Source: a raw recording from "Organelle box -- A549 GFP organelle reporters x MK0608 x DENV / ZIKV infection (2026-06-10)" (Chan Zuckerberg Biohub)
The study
Live human lung adenocarcinoma cells (A549), each well carrying one GFP organelle marker and one mCherry virus reporter, are imaged with or without dengue or Zika virus, and with MK-0608 (an inhibitor of viral genome replication) or its solvent DMSO.

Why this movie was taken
It is one of 16 fields of well D1: dengue virus plus 30 µM MK-0608. Companion wells with this marker are dengue with DMSO, and uninfected with drug or DMSO. Top left: GFP-SEC61B (endoplasmic reticulum), maximum projection that may miss part of the cell depth. Top right: label-free phase, one plane. Bottom left: mCherry pAL40, a dengue infection sensor; from general knowledge, not the record, such sensors sit on the endoplasmic reticulum and enter the nucleus once the viral protease cuts them. Bottom right: merge, GFP green, mCherry magenta. Spinning-disk confocal, 0.352 µm per pixel (fluorescence reduced in size), gamma 0.7, fixed contrast; bright parts may saturate. Four frames, at 0, 6, 12 and 18 h after the first; filming began a few hours after virus was added, dose not given. Cells can move, divide or detach unseen between frames; bleaching, drift and focus are uncorrected. Fields may overlap and are not independent replicates.

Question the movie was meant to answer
In dengue-exposed cells given MK-0608, do the sensor's location, the SEC61B pattern and the cells' appearance change over 18 h, and how?

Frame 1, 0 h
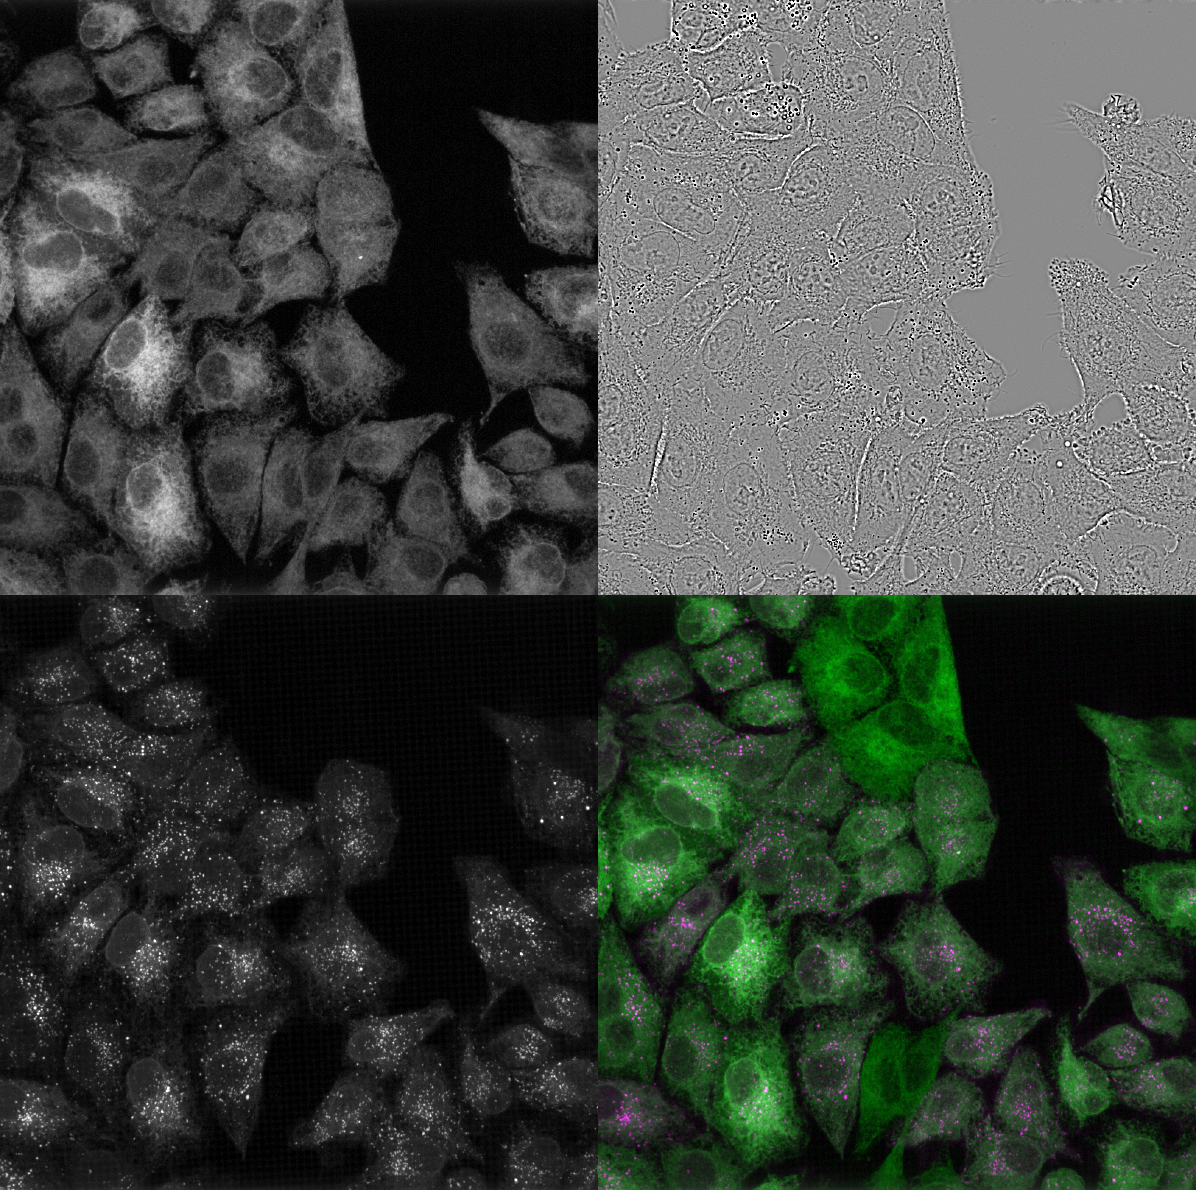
These A549 cells are lung epithelial cells whose endoplasmic reticulum (ER) runs from the nuclear envelope out to the cell edge. SEC61B, part of the channel that feeds new proteins into the ER, marks that network. Dengue is known to translate its polyprotein at this membrane and to remodel it into replication compartments. The viral protease NS2B-NS3 should cut the sensor and send mCherry into the nucleus. MK-0608, a nucleoside analogue, blocks genome copying rather than the protease, so incoming RNA might still make a little protease, but amplification should fail. The movie asks whether the sensor then stays out of the nucleus and the ER keeps its form.

A few hours after virus addition, the cells look largely uninfected. Most are spread in a cohesive sheet bordering open substrate, with only an isolated rounded cell or debris at an edge. SEC61B outlines nuclear rims and a lacy peripheral ER, denser beside the nucleus, at levels that vary between cells. The sensor lies in faint ER-like haze, some nuclear rims and many cytoplasmic puncta. Nuclei carry a dim haze too, typically about as strong as the cytoplasm between puncta; uninfected wells show nearly the same, so this is the sensor's background. The puncta also occur without virus, lack obvious SEC61B counterparts, and are probably mCherry in lysosomes or aggregates. Several SEC61B-positive cells show almost no sensor, so they cannot report infection. Unfilled nuclei this early cannot distinguish drug action from infection not yet detectable.

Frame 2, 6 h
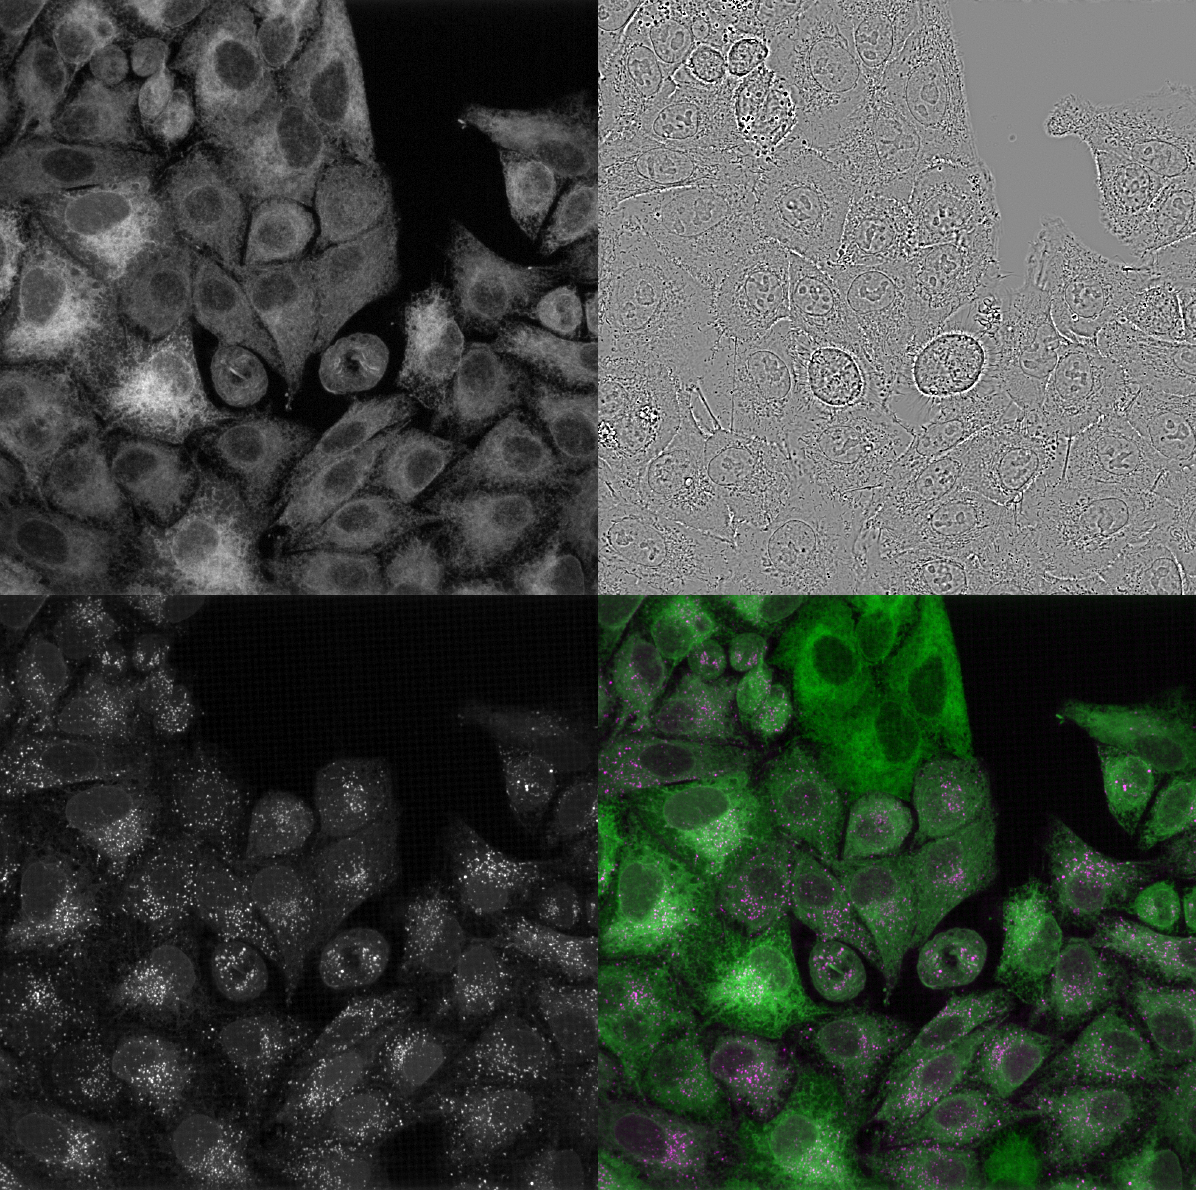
The sensor is beginning to leave the ER in a minority of cells: about a third of the nuclei measured now hold an even mCherry fill at least one and a half times the nearby cytoplasm between puncta, whereas none did at 0 h. Most other nuclei keep the dim background haze. Some of the filled nuclei stay dark for SEC61B, so ER lying above or below them is unlikely to explain all of it. Nuclei in uninfected fields, with or without MK-0608, show no comparable rise at this time, so viral cleavage is the likelier cause. A little protease made from incoming RNA, or incomplete drug action, could both supply it. In dengue with DMSO most measured nuclei are already filled, so release is weaker or later here. Most mCherry remains in puncta beside the nucleus.

The ER keeps its rims and lacy periphery, with no clear collapse or new large clumps. Two cells have rounded up with retraction fibres, curved or bar-like SEC61B sheets and central zones empty of SEC61B and sensor, probably mitosis, when ER is known to rearrange around the spindle. Small rounded cells, some paired, could be recent daughters or dying cells. Neighbours remain spread and shift position, so the sheet looks largely healthy.

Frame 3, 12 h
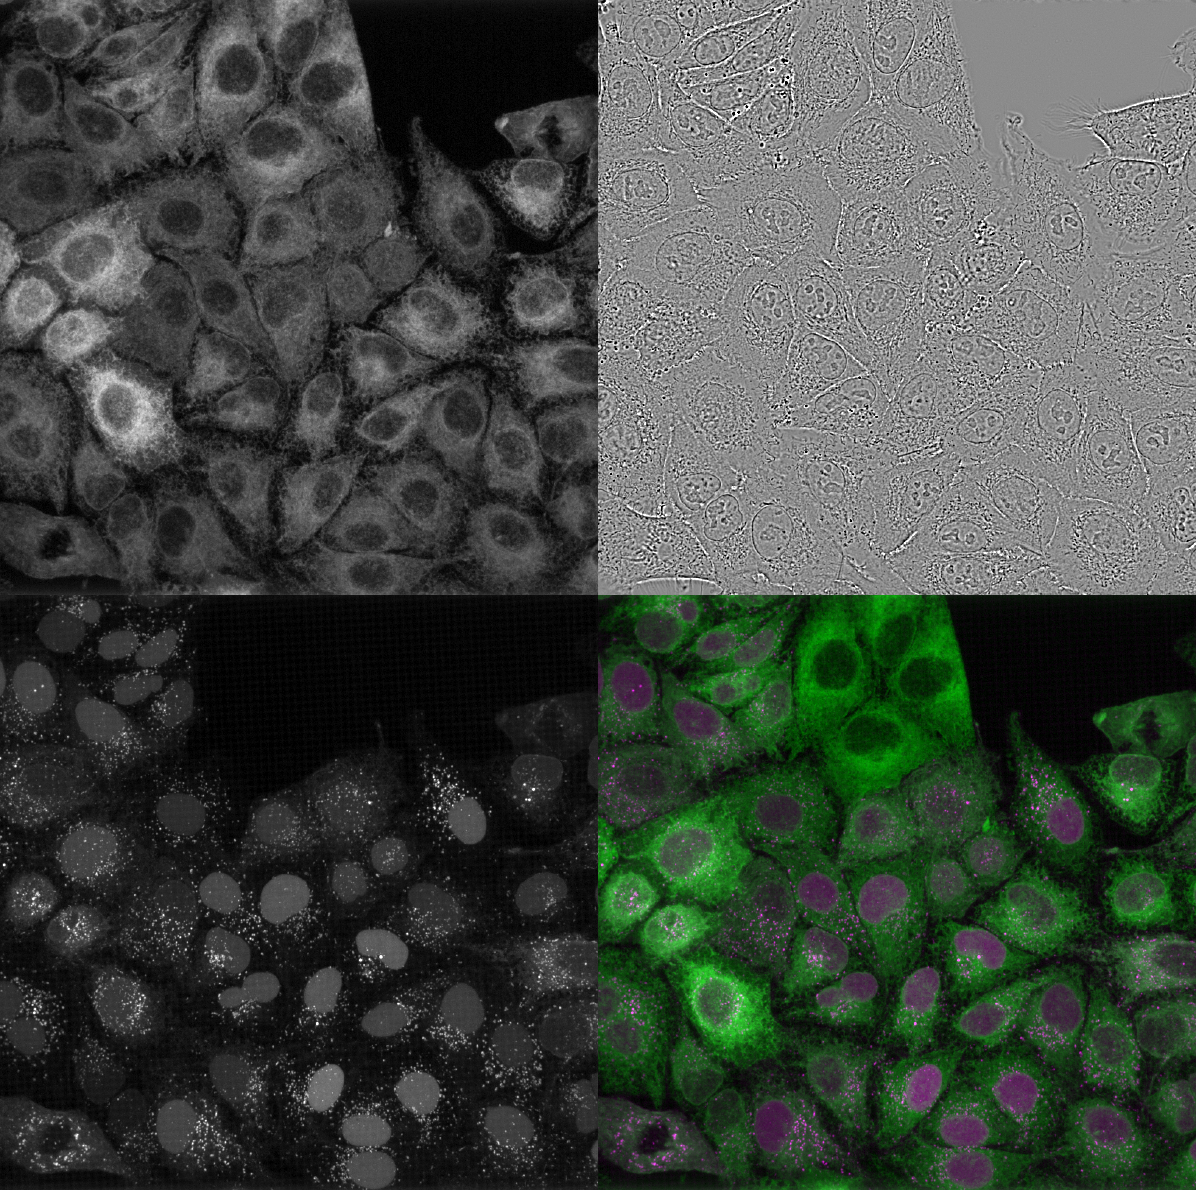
The sensor's mCherry has now moved into the nucleus in many cells across the sheet: their nuclei are evenly filled and clearly brighter than the surrounding cytoplasm, while SEC61B stays low there. This is the pattern expected if NS2B-NS3 frees mCherry from the ER, and uninfected fields, with or without MK-0608, still lack it, so spontaneous cleavage or drug stress is unlikely. Because released mCherry is retained in the nucleus, even scarce protease translated from incoming RNA could build up this signal while MK-0608 blocks copying; incomplete inhibition would look similar. Fill varies widely, probably with viral dose and sensor expression; some nuclei remain dim, and puncta persist.

The ER keeps its lacy network and nuclear rims in most cells. A few cells with filled nuclei have SEC61B gathered in a notch of a kidney-shaped or lobed nucleus, but notched nuclei also occur without virus. Dengue with DMSO already has dense juxtanuclear SEC61B masses in most cells, so ER remodelling lags here. The two rounded cells are gone and smaller spread cells occupy that area, supporting mitosis. These include most of the clearly notched nuclei, so reassembly after division may add to their shape, and their nuclei are already filled. Two other cells have a ragged or bar-like SEC61B-free zone without a nuclear rim, probably condensed chromosomes, so cells still appear to be dividing.

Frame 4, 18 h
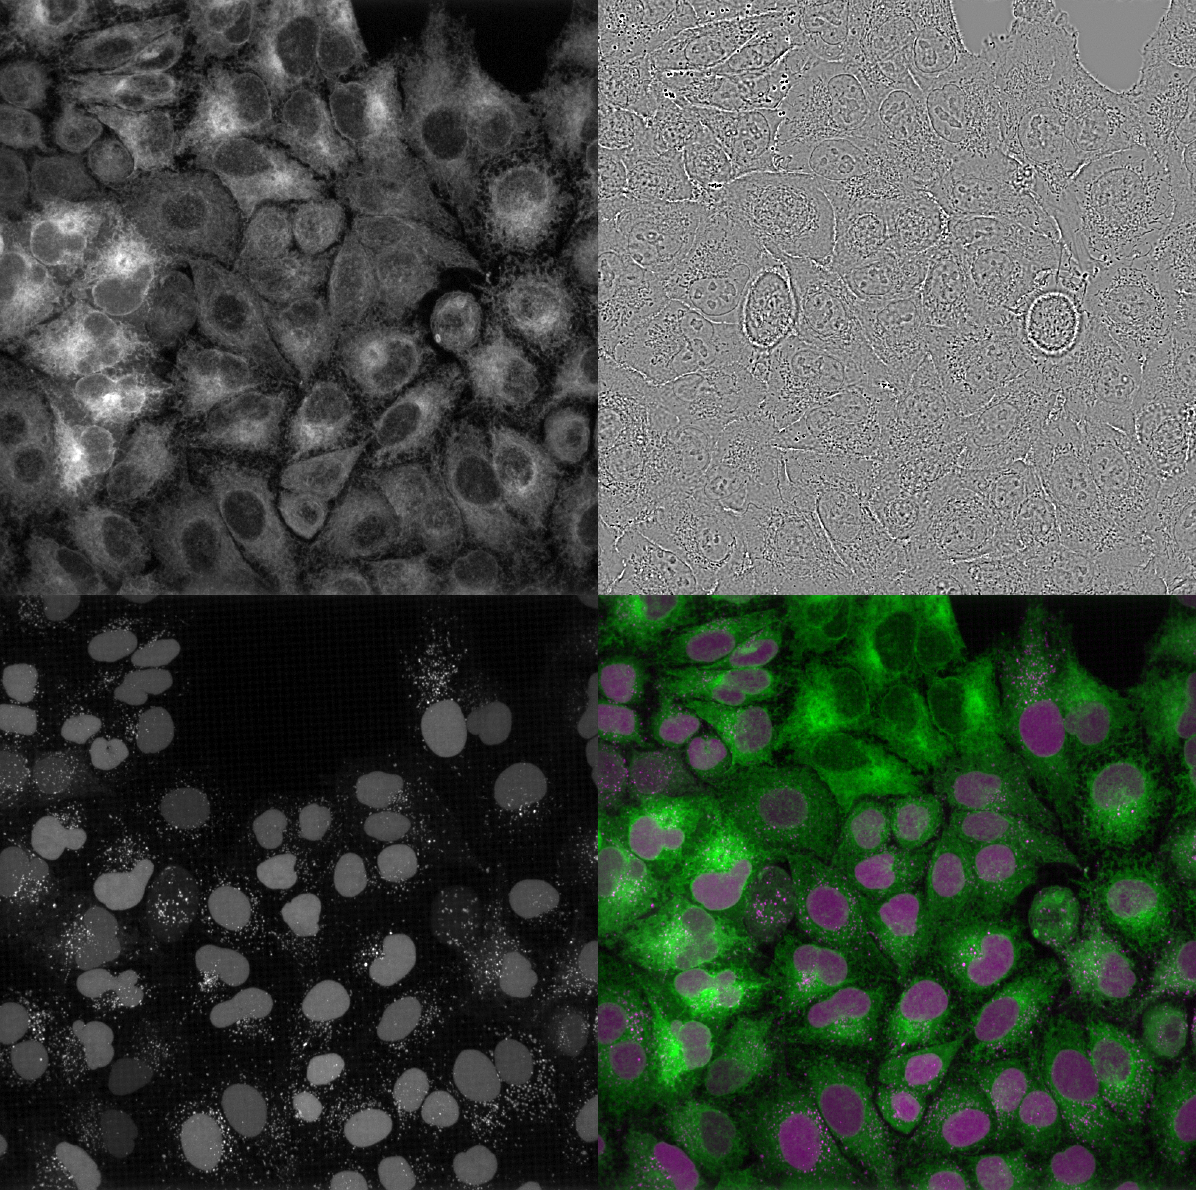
The cells now look infected at the ER as well as by the sensor: SEC61B membrane has gathered into dense masses beside many nuclei, some of which are indented, kidney-shaped or lobed around them. Such patches have risen from about 7 to 25 in the field since 12 h. Nearly all sensor-expressing nuclei are filled with mCherry, typically brighter and more evenly than before, and puncta are sparser in many cells.

Flaviviruses are known to gather ER into replication compartments beside the nucleus as their RNA rises [PMC10754076], so this combination weakens the idea of scarce protease from incoming RNA alone and favours incomplete inhibition. Drug stress is an unlikely cause, because uninfected cells given MK-0608 show neither nuclear fill nor increased masses; notched nuclei alone prove little, since uninfected cells have them too. Dengue with DMSO carries about twice as many, denser masses and reached that state by 12 h, so the drug probably delays and weakens infection here. Sensor-negative cells also gain juxtanuclear SEC61B patches, so the change does not depend on the sensor.

Lacy peripheral ER persists, and cells have spread into part of the open substrate. Two rounded cells lack clear nuclear fill, probably mitotic, though dying is possible; there is no widespread death.

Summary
A549 cells fold and insert new proteins at the ER, where dengue is known to translate and copy its genome. Its protease should cut the ER-bound sensor, letting mCherry collect in the nucleus. MK-0608 should block genome copying, but not cleavage by protease already made.

At 0 h, the sensor lay in faint ER-like haze and cytoplasmic puncta, nuclei carried only background haze, and SEC61B formed nuclear rims and a lacy network. By 6 h, about a third of measured nuclei held mCherry clearly above the nearby cytoplasm. By 12 h, many were clearly filled, to very different degrees, and a few were notched around gathered ER. By 18 h, nearly all sensor-expressing nuclei were filled, puncta were sparser in many cells, and SEC61B had gathered into dense masses beside many nuclei, some indented or lobed, though peripheral ER persisted. Sensor release therefore became obvious before widespread ER reorganisation. Meanwhile cells spread into open substrate, and rounded or rimless cells suggested continuing mitosis. Widespread death was not seen.

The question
Yes, the sensor's location and the SEC61B pattern change, and companion wells help explain why. Nuclear mCherry is faint at 6 h, clear in many cells at 12 h and nearly universal among sensor-expressing cells at 18 h. SEC61B masses are sparse at 12 h and common at 18 h. Cells otherwise stay mostly spread and attached. Uninfected fields, with MK-0608 or DMSO, show neither lasting nuclear fill nor a rise in SEC61B masses, which argues against drug stress and non-viral release. Dengue with DMSO shows filled nuclei in most cells by 6 h and abundant dense masses by 12 h, roughly 6 h ahead and stronger. Together this favours dengue activity that MK-0608 delays and weakens but does not stop. That is plausible at 30 µM, only a few times the reported half-effective range of 5 to 15 µM for flaviviruses [PMC4862633]. The field is not typical of the whole well: another field of D1 still had many unfilled nuclei and few ER masses at 18 h. Only one or two fields per companion condition were compared, and neither viral RNA nor protease was measured.

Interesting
1. Nuclei bend around juxtanuclear SEC61B masses at 18 h. Gathered ER might press on the nucleus, or cytoskeletal or lamina changes might reshape it. Uninfected cells also have notched nuclei, so only the dense masses point to virus; the cause of bending is uncertain. In Zika-infected HeLa cells, ER clusters move to the nucleus without microtubules or actin [PMC10754076], so a lamina or intermediate-filament cause deserves a test. Co-stain double-stranded RNA, NS3, lamin and vimentin.

2. Puncta thin out in many cells as nuclei fill: their total mCherry per cell area halves over 18 h here, but falls only about 10 to 20% in uninfected fields, so bleaching alone is unlikely. If they are lysosomal mCherry, less uncleaved sensor may be reaching lysosomes; dispersal or cell turnover could also explain it. Confidence is moderate. Stain LAMP1, image more often, and compare a cleavage-resistant sensor.

3. Cells appear to divide as sensor release spreads: the two rounded cells at 6 h were replaced by smaller spread cells with filled nuclei at 12 h, when rimless SEC61B-free zones appeared elsewhere. Mitosis may mix nuclear mCherry into the cytoplasm and briefly hide a positive cell, as perhaps in the rounded cells at 18 h. Mitosis is likely, the masking speculative. Track cells every ten minutes with a chromatin marker.

